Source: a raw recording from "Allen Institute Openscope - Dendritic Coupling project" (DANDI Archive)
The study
Awake head-fixed mice, free to run on a wheel, watch a screen while a dual-beam two-photon mesoscope records two depths of visual cortex at once. Mice were habituated to Gabor-patch sequences and natural movies whose patterns were violated in later sessions. The collection was made to ask whether coupling between apical dendrites and cell bodies depends on how well visual input matches predictions.

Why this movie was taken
It is one recording of many, not chosen for what it shows. Male mouse 635489 (Cux2-CreERT2;Camk2a-tTA;Ai93, 159 days old), primary visual cortex; layer 2/3 pyramidal neurons express GCaMP6f (brighter when calcium rises). Left: nominal depth 44 µm, aimed at apical dendrites, may include upper somata. Right: 166 µm, aimed at cell bodies. A bright cell can ghost at the same spot in the other panel. Blank screen 0 to 9.8 s, then regular Gabor sequences without violations to 50.2 s (four 0.3 s images, 0.3 s blank, repeating every 1.5 s). Recorded running speed is 0 throughout. Recorded at 9.5 Hz, three raw frames averaged per movie frame (160 frames, about 0.3 s each), so faster changes are blurred. Motion-corrected and denoised by the authors; fixed contrast set separately per panel, gamma 0.7. Scale not recorded; view may be rotated or mirrored.

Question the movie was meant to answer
What activity, if any, appears in each plane during blank screen and Gabor sequences, and how do the two planes compare?

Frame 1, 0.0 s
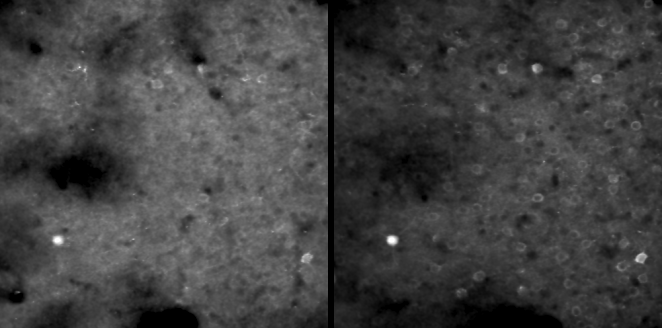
Layer 2/3 pyramidal neurons of mouse visual cortex sit here at rest, filmed at two depths. Their cell bodies send apical dendrites up toward the pia, where the tufts receive largely long-range and feedback input, while basal dendrites near the soma collect more local and feedforward drive. Spikes let calcium in through voltage-gated channels, and dendrites can also raise calcium locally; GCaMP6f reports both. The experiment asks how tightly these compartments are coupled as predictable Gabor images arrive.

In the deeper plane, many somata appear as thin rings because GCaMP6f fills the cytoplasm and is largely excluded from the nucleus. The shallow plane is mostly a fine, diffuse felt of neuropil, probably intermingled dendrites and axons, with a few bright short processes. Blood vessels and their shadows account for the dark patches in both.

The screen is blank and the mouse is still, and most somata are dim, consistent with sparse firing. One very bright cell lacks a dark nucleus; it may be highly active or chronically overfilled with indicator, which one frame cannot settle. It and several other bright somata occupy matching positions in both planes, so their shallow copies are probably crosstalk rather than separate cells.

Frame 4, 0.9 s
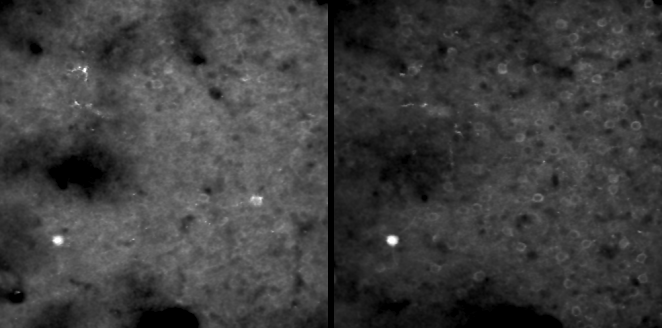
Without a stimulus, the layer 2/3 cells show brief, scattered calcium transients. Several deep somata that were bright at the start, including one near the field's edge, fade within about 0.3 to 0.9 s, as expected when calcium is cleared and GCaMP6f releases it after a burst. Their shallow copies fade with them and stay a bit under half as bright, which supports crosstalk.

Meanwhile a cluster of fine, branched processes in the shallow plane lights up by 0.6 s and stays bright, probably dendrites carrying either back-propagating spikes or local calcium entry. Short processes also brighten in the deep plane at the same time. Some lie at nearly matching positions, but several are brighter below than above, too bright to be mere ghosts, so both depths probably hold active dendrites there.

By 0.9 s one shallow soma, faint before, brightens abruptly. No deep cell brightens at that spot, so it is probably a genuine upper neuron. The very bright cell rises by about a tenth to 0.6 s and is slipping back by 0.9 s, so its calcium is changing, although chronic indicator overfilling may add to its brightness.

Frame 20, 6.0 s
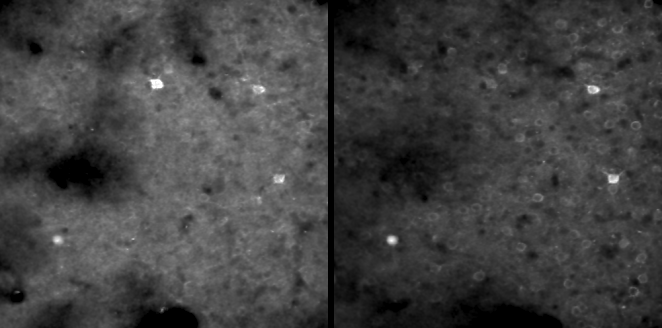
Layer 2/3 keeps up sparse spontaneous activity under the blank screen, with different cells taking turns. The branched dendrites and the upper soma active at 0.9 s are dim again by 1.9 s. A deep soma fires at 1.3 s, another around 3.8 s and one near the field's edge at 4.1 to 4.4 s, each with a weaker shallow copy.

From 4.7 to 5.0 s, several separate thin shallow processes light up together without a deep counterpart and are gone by 6.0 s. They are probably dendritic segments, but their parent soma may lie outside both planes, so this does not establish a local dendritic event.

By 6.0 s three somata are bright together. One is strong only in the shallow plane, where its faint ring was already visible, so it is an upper neuron. The other two appear in both planes, probably deep cells with ghosts. Shared internal drive or chance could explain the timing.

The very bright cell has lost roughly 30% of its excess signal since 0.6 s. Such a slow slide, over seconds, suggests slowly falling calcium, though bleaching or a focus shift remains possible.

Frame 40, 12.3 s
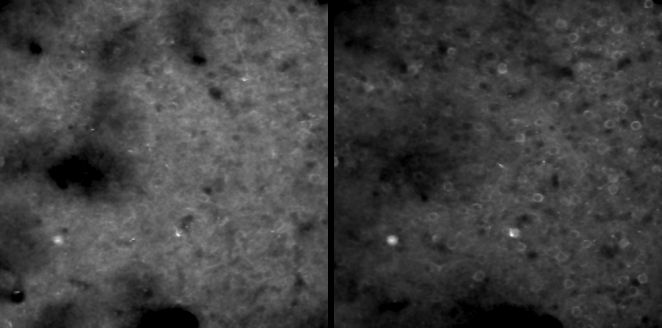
The layer 2/3 population stays sparsely active as Gabors replace the blank screen at 9.8 s, with no field-wide rise in either plane. A sparse response is plausible because V1 pyramidal neurons are usually selective for orientation and position.

The three bright somata decay first. By 6.9 s both deep cells and their ghosts have largely faded, while the upper neuron is still a bright ring and fades by 8.2 s, perhaps because its burst was later or stronger. Two other deep cells flash at 6.6 s.

From 8.5 to 9.2 s a shallow patch with a thin process lights up without an obvious deep counterpart, and it is nearly gone by 10.1 s. At 9.5 s, still before the Gabors, the separate shallow processes of 4.7 to 5.0 s light again along the same paths, strongest at 9.8 s. Their joint return suggests one apical tuft, or neighbours sharing input, and shows that they did not need the stimulus. A short process outlasts them; it is stronger in the deep plane, so its shallow match is probably a ghost.

By 12.3 s one deep soma brightens, with a small shallow copy. One event cannot show that a Gabor drove it.

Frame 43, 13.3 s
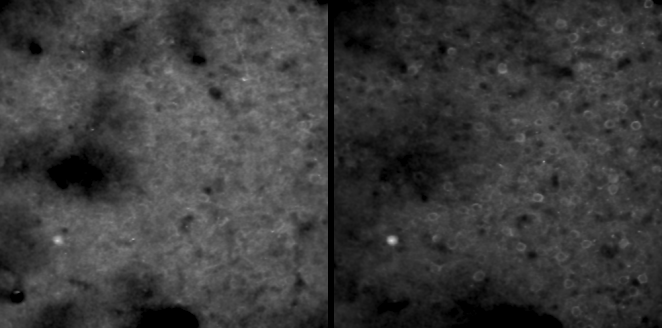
The layer 2/3 cell that brightened at 12.3 s ends its transient: it is down to about half by 12.6 s and a fifth by 12.9 s. A short burst followed by calcium clearance and GCaMP6f unbinding would produce this fast fall. Its small shallow counterpart fades alongside at 0.40 to 0.45 of the deep signal, the same share seen in copies of other deep cells, so it is probably crosstalk rather than the cell's own apical dendrite.

The decay spans the blank scheduled at about 12.5 to 12.8 s, and the cell has not relit by 13.3 s, about 0.5 s into the next sequence. That does not rule out tuning to a later Gabor.

The tissue between cells also dims slightly and broadly, in both planes together. Less pooled neuropil activity is possible, but similar swings occurred on the blank screen, and a focus or brightness shift could mimic it. No new soma clearly activates in either plane, so activity remains sparse.

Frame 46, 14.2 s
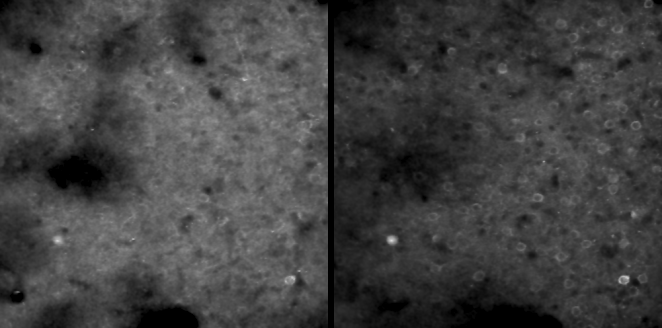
Two small parts of the layer 2/3 network become active in turn. A compact structure, smaller than a whole soma and probably a thick dendrite or the cap of a soma, brightens abruptly by 13.6 s and is down to about half by 14.2 s, the fast rise and slower fall expected of a brief calcium entry read by GCaMP6f. It appears at matching positions in both planes, but the shallow match has only about half the deep signal, as ghosts of deep cells do. Its source is therefore probably deep, and it is not evidence of two coupled compartments.

A nearby soma then begins to brighten at 13.9 s and is strong at 14.2 s, probably because continued spiking adds calcium. Its shallow counterpart has the same ring outline and rises with it; a soma-shaped ring fits crosstalk better than the cell's own apical dendrite.

The compact structure lights around the third Gabor and the soma around the fourth, remaining bright into the blank. Stimulus drive is possible, but a single occurrence cannot distinguish it from spontaneous firing. Most other cells remain quiet.

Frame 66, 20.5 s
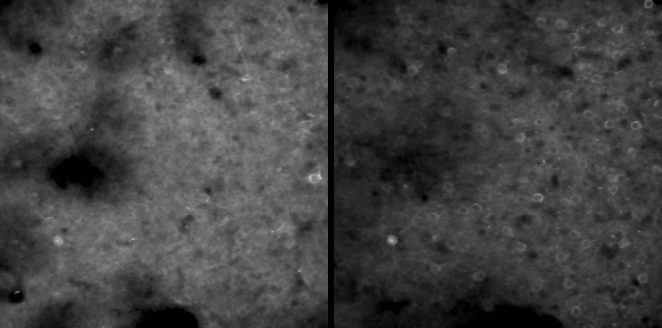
Layer 2/3 activity keeps passing among different cells and processes through several Gabor sequences, and dendrites seen earlier return. The soma lit at 14.2 s has largely faded by 15.1 s but fires again at 15.8 s. At 15.1 s the fine branched shallow processes of 0.6 to 0.9 s light again, with thin deep processes nearby as before; such repeats suggest that each cluster belongs to one cell or a few cells sharing input.

The separate shallow processes of 5.0 and 9.8 s also return. At 15.1 s some are bright and others barely change, but by 16.7 s all peak together. The uneven event could be branch-specific calcium entry; in layer 5 tufts of mouse V1 such events were only about 3% of transients (PMC6974354). Without a traced soma, separate parent cells remain possible.

Upper neurons light only in the shallow plane at 15.8 and 20.2 to 20.5 s. A deep soma near the edge fires at 14.8 and again at 18.6 s and another at 19.6 s, with shallow copies that are probably ghosts. The persistently bright cell is somewhat dimmer while the surrounding tissue is not, favouring falling calcium over field-wide bleaching. No population-wide Gabor response appears.

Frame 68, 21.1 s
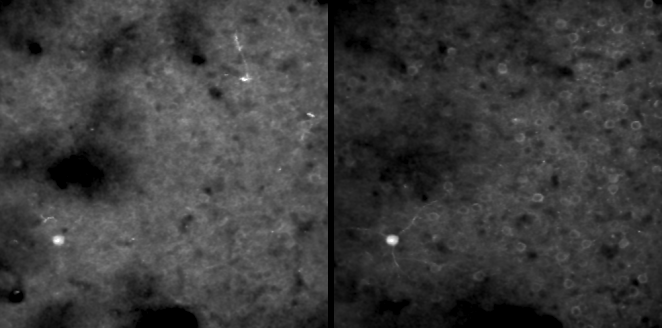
The persistently bright layer 2/3 neuron has fired a probable burst: its soma is steady through 20.8 s and much brighter by 21.1 s, while its proximal dendrites, faint before, stand out as radiating branches in the deep plane. Joint soma and dendrite brightening fits spikes back-propagating and opening voltage-gated calcium channels, though this frame rate cannot show where calcium rose first. The cell still responds strongly, so its filled nucleus cannot mean it is silent; the earlier slow dimming was probably decaying calcium.

Its round shallow copy is probably crosstalk, but a curved process beside it brightens in the shallow plane without a clear deep match. That could be the cell's own apical branch, although no connection is visible.

Elsewhere, a shallow process with a bright end strengthens by 20.8 s and peaks at 21.1 s, and another short one brightens, while the upper soma fades. This falls around the third Gabor, but one occurrence cannot show stimulus drive.

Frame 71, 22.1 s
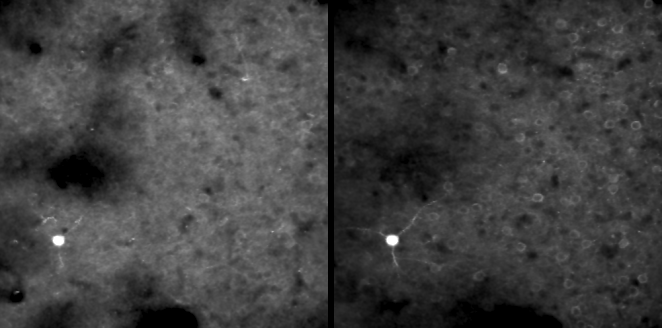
The strongly active layer 2/3 neuron reaches its dendritic peak and then starts to recover. Calcium climbs further in its soma and radiating deep dendrites by 21.5 s, and extra thin processes appear nearby, probably more of its basal tree. The dendrites are dimmer by 22.1 s while the soma still looks saturated. Thin dendrites often clear calcium faster because of their high surface-to-volume ratio, but clipping hides whether the soma is also falling.

In the shallow plane, the soma's copy gains branches that match the deep dendrites, so these are probably crosstalk. The curved process is different: it is strong there, with at most a faint deep match, and rises and fades with the deep dendrites. This strengthens the case for the cell's own apical branch, coupled by back-propagating spikes, though the link remains untraced. A separate shallow fragment nearby brightens and fades too.

The peak comes around the fourth Gabor's end, but most somata stay quiet. The other shallow processes decay, probably independently.

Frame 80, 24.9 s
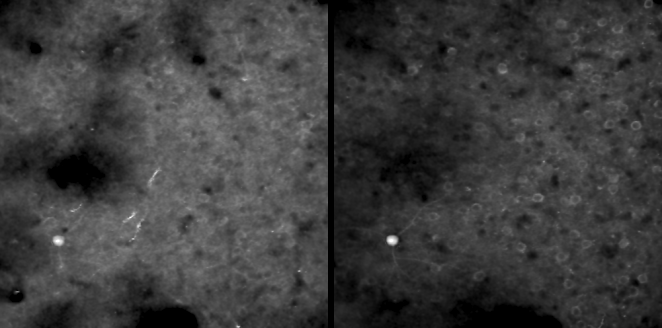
The strongly active layer 2/3 neuron recovers, while a familiar set of shallow processes activates. The neuron's deep dendrites fall sharply by 22.7 s, but its soma fades gradually and still outshines its neighbours at 24.9 s. This supports slower calcium clearance in the larger soma; the saturation that hid its decline has now lifted. The curved shallow process fades with the deep dendrites, again consistent with its being this cell's branch.

The separate shallow segments that lit together at 5.0, 9.8 and 16.7 s begin to brighten at 24.6 s and are strong at 24.9 s, without clear deep counterparts. Their fourth joint appearance makes one apical tuft, or neighbours with strongly shared input, more likely. The burst neuron keeps fading, so it is an unlikely source, but a parent soma outside both planes could have sent them spikes. They began in the blank after a fourth Gabor here but were already active on the blank screen, so the stimulus is not needed.

Meanwhile, deep somata brighten briefly at 24.0, 24.3 and 24.6 s, the latter two with fainter, probable ghosts. Somatic activity remains sparse.

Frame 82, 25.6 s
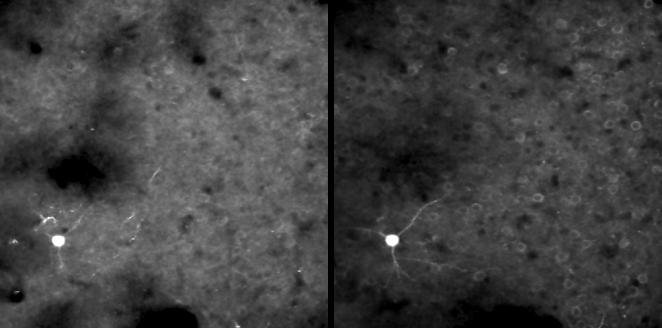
The strongly active layer 2/3 neuron probably fires a second burst before fully recovering from its first. Its soma rises slightly by 25.2 s and looks saturated at 25.6 s, when the deep dendrites light again along the same radiating paths, as back-propagating spikes would do. Branches around its shallow copy match that deep tree and are probably crosstalk.

The curved shallow process, lacking a clear deep match, joins this second event too, making it more likely to be the cell's own apical branch. It and a small patch farther to the side begin brightening by 25.2 s, while the deep dendrites barely change. Dendritic calcium entry could lead, but the soma is already rising and the frame averaging prevents ordering them.

The separate shallow segments fade meanwhile, further evidence that they belong to other cells. Both bursts are strong around a third Gabor, but the two intervening sequences evoked no comparable burst, so stimulus drive remains unproven.

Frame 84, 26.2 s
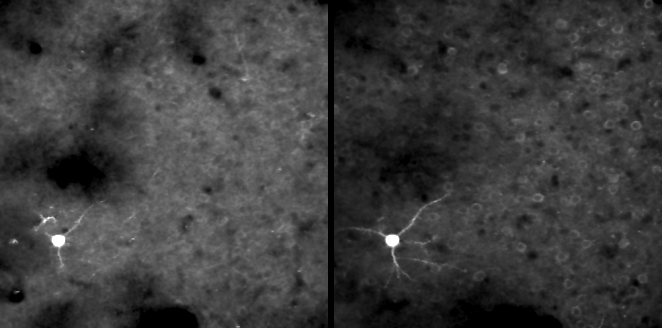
The strongly active layer 2/3 neuron reaches the peak of its second burst. Its thick proximal deep dendrites still gain calcium to 26.2 s, while their thinner distal parts have levelled off by 25.9 s. Continued back-propagating spikes would load the tree this way, with thick branches filling and clearing more slowly because of their small surface relative to volume. The soma remains saturated, so its own time course is hidden.

The curved shallow process is strongest at 25.9 s and about a tenth lower by 26.2 s, a course closer to the deep distal branches than to the trunks. The faint deep stub at its matching position is much weaker and does not follow the deep trunks, so that stub is probably crosstalk from above and the process is not a ghost. Its timing is what a thin branch of this cell could show, so it does not loosen the apparent coupling; another cell's dendrite remains possible because no link is traced.

The separate shallow segments nearly vanish. The proximal rise continues from the fourth Gabor into the blank, resembling the first burst's timing, while other somata stay quiet.

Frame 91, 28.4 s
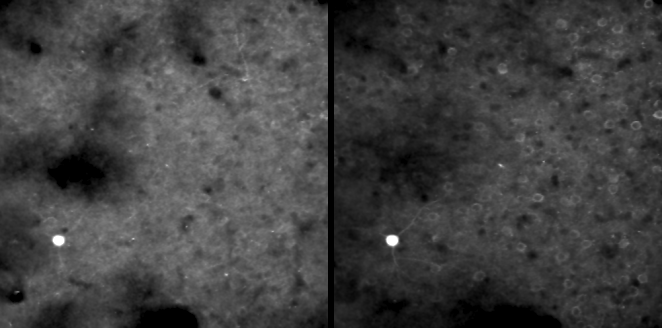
The strongly active layer 2/3 neuron stops loading its dendrites with calcium and recovers, probably because its burst has ended. Its deep dendrites fall steeply from 26.2 to 26.8 s and then slowly. Finer side branches fade first, while the thicker proximal trunks remain faintly visible at 28.4 s. This fits quicker clearance where membrane area is large relative to volume, although thin branches also drop sooner into the background. The soma stays saturated, so its calcium remains high.

The curved shallow process fades too and is barely visible by 27.8 s, compatible with the same cell but not proof of it. The whole sequence from 26.3 to 27.8 s passes without another burst, so a Gabor response, if there is one, is unreliable.

Elsewhere, a deep soma at the field's edge brightens by 28.1 s and is already dimmer at 28.4 s. A short process then lights in the deep plane with a fainter shallow match, probably a dendrite segment plus crosstalk. Activity remains sparse.

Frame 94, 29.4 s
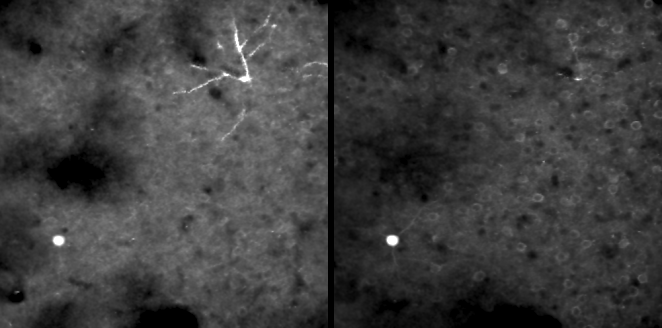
A layer 2/3 neuron floods much of a dendritic tree with calcium, probably its apical tuft. In the shallow plane the branches are only faintly outlined through 28.7 s, then light along their length by 29.0 s and strengthen by 29.4 s. They converge on a bright node, probably where an ascending trunk enters this plane and divides. The same node and main branch lit alone at 21.1 s, with the side branches dark, so calcium can rise in part of this tree or fill most of it. Separate segments rising in step nearby may be the same tree dipping out of focus, or other cells.

Such joint brightening argues against input confined to one branch. A back-propagating burst or a tuft-wide dendritic calcium spike could cause it. No deep soma clearly rises alongside, but the parent may lie outside that plane. The deep plane shows a weaker trunk, probably crosstalk, and a compact spot under the node. That spot was almost absent at 21.1 s although the shallow node was nearly as bright as at 29.0 s, so part of it could be the ascending trunk itself.

The rise begins around the fourth Gabor's end or following blank, too little to establish stimulus drive. The earlier burst neuron's deep dendrites keep fading.

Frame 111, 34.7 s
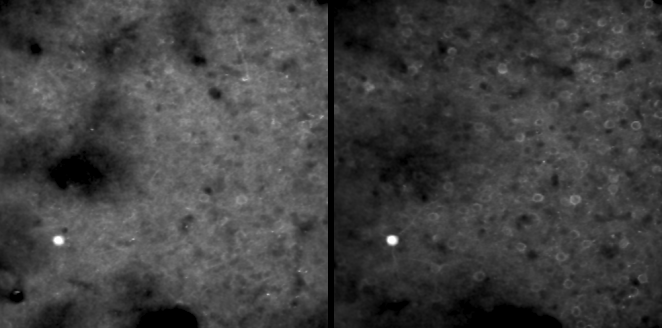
The layer 2/3 dendritic tree clears its calcium without a second flood, while the strongly active neuron fires a small extra burst. The tree's fine branches are almost gone by 30.3 s, while the thicker trunk and node dim more slowly toward their faint resting outline. Three more sequences begin from 30.8 s without a comparable tree event, so reliable Gabor drive is unlikely.

The strongly active neuron's deep dendrites relight at 31.6 s to roughly a quarter of their 26.2 s level and fall back by 32.2 s; its soma only begins to leave saturation by 34.7 s. The curved shallow process barely responds, to about 4% of its 25.9 s peak. Either a small burst failed to invade it, or it belongs to another cell. In layer 5 of mouse V1, about 40% of somatic events fade on the way to the tuft (PMC6974354).

Activity also passes to other cells. The compact deep source of 13.6 s lights at 30.3 s with a ghost. The recurring separate shallow processes, quiet through the tree's flood, light together at 31.2 to 31.6 s and are gone by 32.2 s. A ring-shaped deep soma is bright at 33.5 to 33.8 s with a probable ghost, and both have largely faded by 34.7 s.

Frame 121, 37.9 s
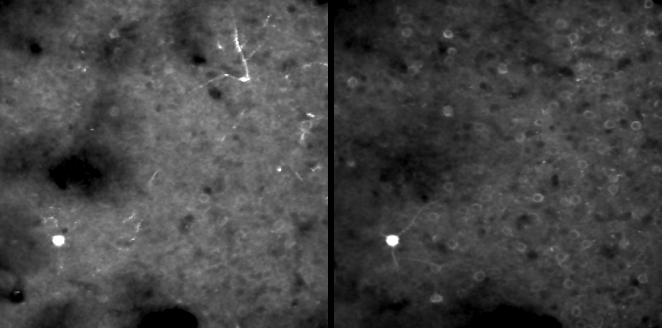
The same layer 2/3 dendritic tree floods with calcium again, and the strongly active neuron fires again weakly. The shallow tree keeps its faint resting outline through 37.2 s, then its node, trunk and side branches are bright by 37.6 s and brighter at 37.9 s. Recurrence along the same paths supports one connected tree, driven by back-propagating spikes or a tuft-wide dendritic spike. The deep plane again shows a weaker trunk and a spot under the node, too weak to be the source of the shallow tree as a ghost; its parent soma remains unidentified.

The strongly active neuron's soma, which had slipped below saturation, rises at 36.9 s; its deep dendrites strengthen at 37.9 s to about a quarter of their 26.2 s level, and this time the curved shallow process joins. Shallow processes near the field's edge and several deep somata also light, so activity is briefly more shared than before. The tree's rise begins around the third Gabor, not at the fourth Gabor's end as at 29.0 s, and most sequences evoked no such event.

Earlier, two ring-shaped upper neurons light in turn at 36.0 and 37.2 s, and a deep cell with its probable ghost flashes at 36.9 s. The recurring separate shallow processes light at 36.0 s and again at 37.6 to 37.9 s.

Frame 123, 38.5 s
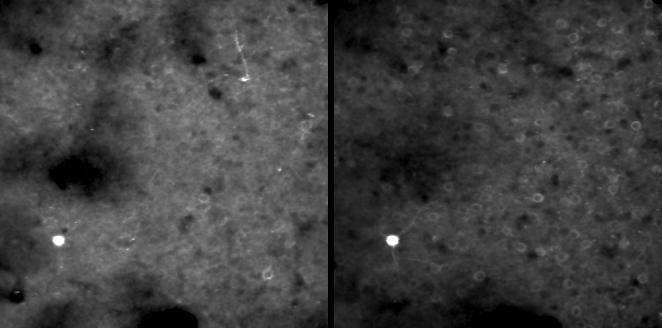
The brief shared activity of layer 2/3 ends, and most active compartments clear calcium together. The shallow tree dims moderately by 38.2 s, in the scheduled blank. By 38.5 s its fine side branches have almost gone, while the trunk and node stay bright, the same order as after its first flood. There is no new rise in the tree, so its calcium entry has probably stopped. Scattered shallow segments fade in step. Most deep somata that had brightened also dim, although two reach their peak only at 38.2 s before fading. Common input or a shared internal state could explain the near-synchrony, but chance overlap is possible.

The strongly active neuron's deep dendrites lose about half of their added signal by 38.5 s and remain faintly visible. The curved shallow process nearby loses slightly more. The two decline broadly together, so this decay alone does not argue for a different parent cell.

At 38.5 s a ring-shaped soma with a short pointed extension brightens in the shallow plane without a matching deep rise, so it is probably an upper neuron. It lights around the first Gabor of a new sequence, but one event cannot establish stimulus drive.

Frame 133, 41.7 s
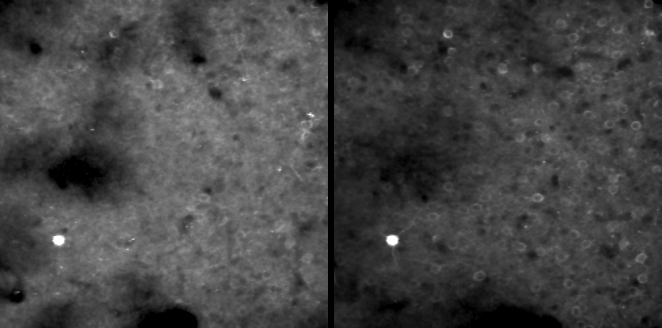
Layer 2/3 returns to brief bursts in individual cells, with several deep somata active close together. The pointed upper neuron has already dimmed by 39.1 s, so its calcium entry was short. Two deep somata near the field's edge then brighten. One soon fades while the other strengthens by 39.4 s, when two more deep cells light elsewhere. Their shallow counterparts at matching positions are weaker, one of them barely visible, and are probably crosstalk. This cluster spans the third and fourth Gabors, but the next sequence brings no comparable group, and most transients largely decay by 40.7 s.

The shallow tree's trunk and node keep clearing calcium toward their resting outline. At 41.7 s, several shallow processes near the edge brighten together without clear deep matches while that tree stays dim, suggesting that they belong to another cell or cells. A separate deep soma lights then too, with a probable ghost, but no visible connection links it to those processes. The strongly active neuron's deep dendrites hold a low plateau to about 40.4 s and then decline, without another clear burst.

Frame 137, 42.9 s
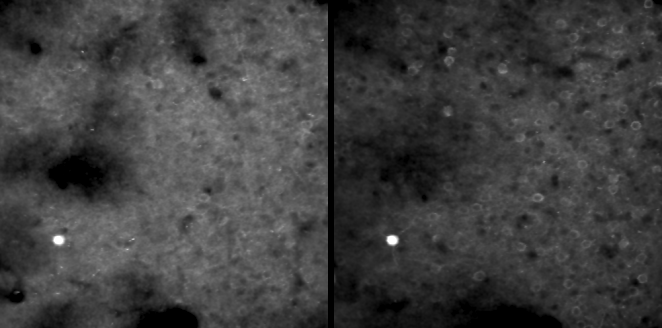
Layer 2/3 activity hands over from shallow processes to two deep neurons. The shallow processes near the edge hold their calcium through 42.0 s, when a bright spot and thin process slightly apart even strengthen. All have dimmed by 42.3 s and are faint by 42.9 s, so calcium entry has probably stopped in them together. A faint ring among them could be an upper neuron's soma, a possible local source, but the connections are not traceable.

The deep soma lit at 41.7 s fades alongside its shallow counterpart. Another then brightens at 42.3 s, is strongest at 42.6 s and is already falling at 42.9 s, probably after a short burst. It looks filled, either because the plane misses its nucleus or because indicator has entered it. A ring-shaped neighbour rises by 42.6 s and stays bright. Both have faint shallow matches, probably crosstalk. Their staggered onsets span the fourth Gabor and blank, which does not establish stimulus drive. The burst neuron's deep dendrites keep fading.

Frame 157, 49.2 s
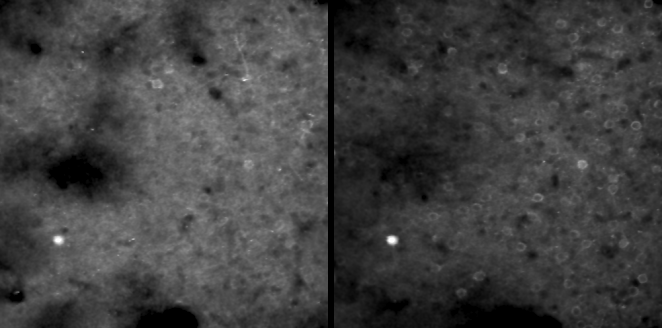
Two sets of layer 2/3 dendrites now flood with calcium, first separately and then together. The shallow processes near the edge are bright at 43.9 s while the branching tree rests, then relight alongside the tree at 47.0 s. Recurrence of the same segments suggests one tuft, but firing without the tree argues for a separate parent cell. Shared input or internal state could explain the later overlap. The tree's weaker deep match is again strongest under its node, so the shallow flood is not crosstalk from below.

This third full flood begins at 46.7 s, around the fourth Gabor, against the third Gabor at 37.6 s and the blank at 29.0 s. The place in the sequence is not fixed, and most sequences brought no such event, so Gabor timing stays only a hint. By 48.3 s its fine branches fade before its trunk.

The upper neuron that was bright at 6.0 s fires again at 48.0 to 48.3 s in the shallow plane, with at most a faint deep ghost, and dims by 49.2 s. One deep soma with a probable ghost flashes at 46.1 s and relights at 48.0 and 49.2 s; another flashes at 46.7 s. The strongly active neuron's proximal dendrites relight faintly at 43.9 s, then almost vanish while its soma dims.

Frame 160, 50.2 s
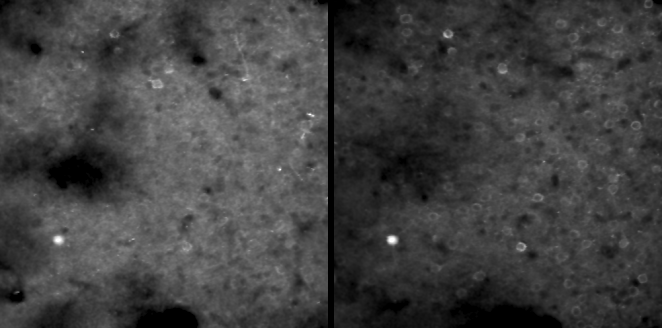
Layer 2/3 hands activity from one deep neuron to two others, while the shallow processes near the edge light again without the branching tree. The deep soma that relit at 49.2 s stays strong through 49.5 s and is close to baseline by 49.9 s, with its probable ghost, so its burst was brief. A second deep ring is then bright at 49.9 s, and a third strengthens to 50.2 s. Both have weaker matching rings in the shallow plane, probably crosstalk.

The shallow processes and a separate compact spot rise clearly by 49.9 s with no obvious deep match, while the tree keeps its faint resting outline. This strengthens the case for a different parent cell, although no soma can be traced. They light around the fourth Gabor, as at 43.9 s, but not at 41.7 s, so the timing is only suggestive. Activity ends as it began, sparse in both planes, and neither shows a consistent field-wide Gabor response.

